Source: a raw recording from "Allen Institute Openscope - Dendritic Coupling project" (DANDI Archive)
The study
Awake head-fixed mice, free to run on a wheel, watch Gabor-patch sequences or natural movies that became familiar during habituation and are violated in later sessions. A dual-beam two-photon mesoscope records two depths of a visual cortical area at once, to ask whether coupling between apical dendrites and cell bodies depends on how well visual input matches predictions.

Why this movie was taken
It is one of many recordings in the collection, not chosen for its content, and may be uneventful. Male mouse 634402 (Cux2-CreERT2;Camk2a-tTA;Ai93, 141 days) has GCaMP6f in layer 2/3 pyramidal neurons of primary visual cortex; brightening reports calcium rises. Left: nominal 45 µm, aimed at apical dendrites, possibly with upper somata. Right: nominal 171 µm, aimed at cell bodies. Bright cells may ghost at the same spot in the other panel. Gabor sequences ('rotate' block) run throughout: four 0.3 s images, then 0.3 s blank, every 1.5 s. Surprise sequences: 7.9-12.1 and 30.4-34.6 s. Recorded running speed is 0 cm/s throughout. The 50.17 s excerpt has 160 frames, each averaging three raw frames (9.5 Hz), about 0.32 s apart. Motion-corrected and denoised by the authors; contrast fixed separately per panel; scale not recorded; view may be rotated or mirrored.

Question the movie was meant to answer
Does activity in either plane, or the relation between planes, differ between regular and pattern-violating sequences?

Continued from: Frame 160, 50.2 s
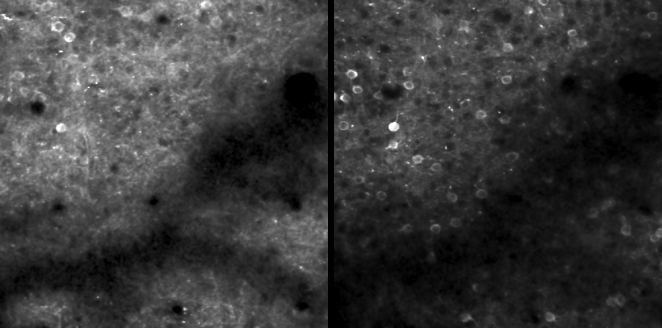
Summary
Layer 2/3 pyramidal neurons integrate visual drive near the soma with feedback on apical tufts. Spikes and dendritic depolarisation admit calcium, which GCaMP6f reports. The population fired sparsely, as brief events in single cells. Beneath them the neuropil in both planes followed each 1.5 s sequence, about 4 to 5% brighter early than late. Known neuropil responses in V1 are likewise weakly visible but reliable (PMC5519560).

A few neurons recurred. One, with a widespread arbor, lit its deep dendrites at 6.9, 8.5, 10.7, 12.9, 14.5, 36.0, 38.5, 41.3 and 44.8 s, often with differently shaped shallow processes. Spikes back-propagating into apical dendrites would explain this. An irregular profile beside the persistently bright cell flared weakly at 8.2 s, then at 11.4, 15.8, 23.3, 29.3, 30.9, 33.8, 36.9, 44.5, 47.3 and 50.2 s. One ringed soma burst about 14 times, mostly late in sequences (4.4, 10.4, 26.8, 48.0 s). Three shallow branches flared together at 6.6 and 12.6 s without a visible soma. Many shallow rings were probably ghosts.

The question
This movie answers the question only partly, and weakly. Neuropil level and its sequence-locked swing did not differ clearly between surprise and regular sequences in either plane. The arbor, the irregular profile and the ringed soma each fired in both conditions, so none needs the surprise. The irregular profile flared in 4 of 6 surprise and 7 of 28 regular sequences, a difference that chance could produce. Shallow brightening per deep flare of the arbor varied about five-fold; the two surprise bursts (8.5, 10.7 s) lay toward the upper end but overlapped regular ones (44.8 s). A change in coupling is therefore neither shown nor excluded. Ghosts, vessel shadow, 0.32 s frames and only two blocks limit this. Ghost-corrected traces over many sequences are needed.

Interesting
1. The irregular profile always peaked 0.3 to 0.6 s into a sequence, and a blurred deep cell usually did so too (20.2, 27.8, 39.8 s), while the ringed soma favoured 0.9 to 1.2 s. Different neurons probably respond to different images. Confidence is high for the irregular profile's timing, low for the ringed soma. A distant shallow segment usually flared with the irregular profile. Test: average over many sequences, with image order shuffled.

2. The arbor's shallow processes rose strongly in some bursts (10.7, 44.8 s) and barely in others (12.9, 14.5 s), although deep branches rose similarly. Graded back-propagation or added tuft input could explain this. Confidence is moderate that it varies, low on the cause. Test: image soma and tuft quickly while silencing feedback.

3. The arbor's blurred soma stepped up with each burst but faded over several seconds, far more slowly than its dendrites, so its slow dimming probably reflects clearance between bursts. Heavy indicator buffering or a filled nucleus could explain this. Confidence is moderate that it is the same cell, low on the cause. Test: volumetric imaging with a calcium-independent marker.

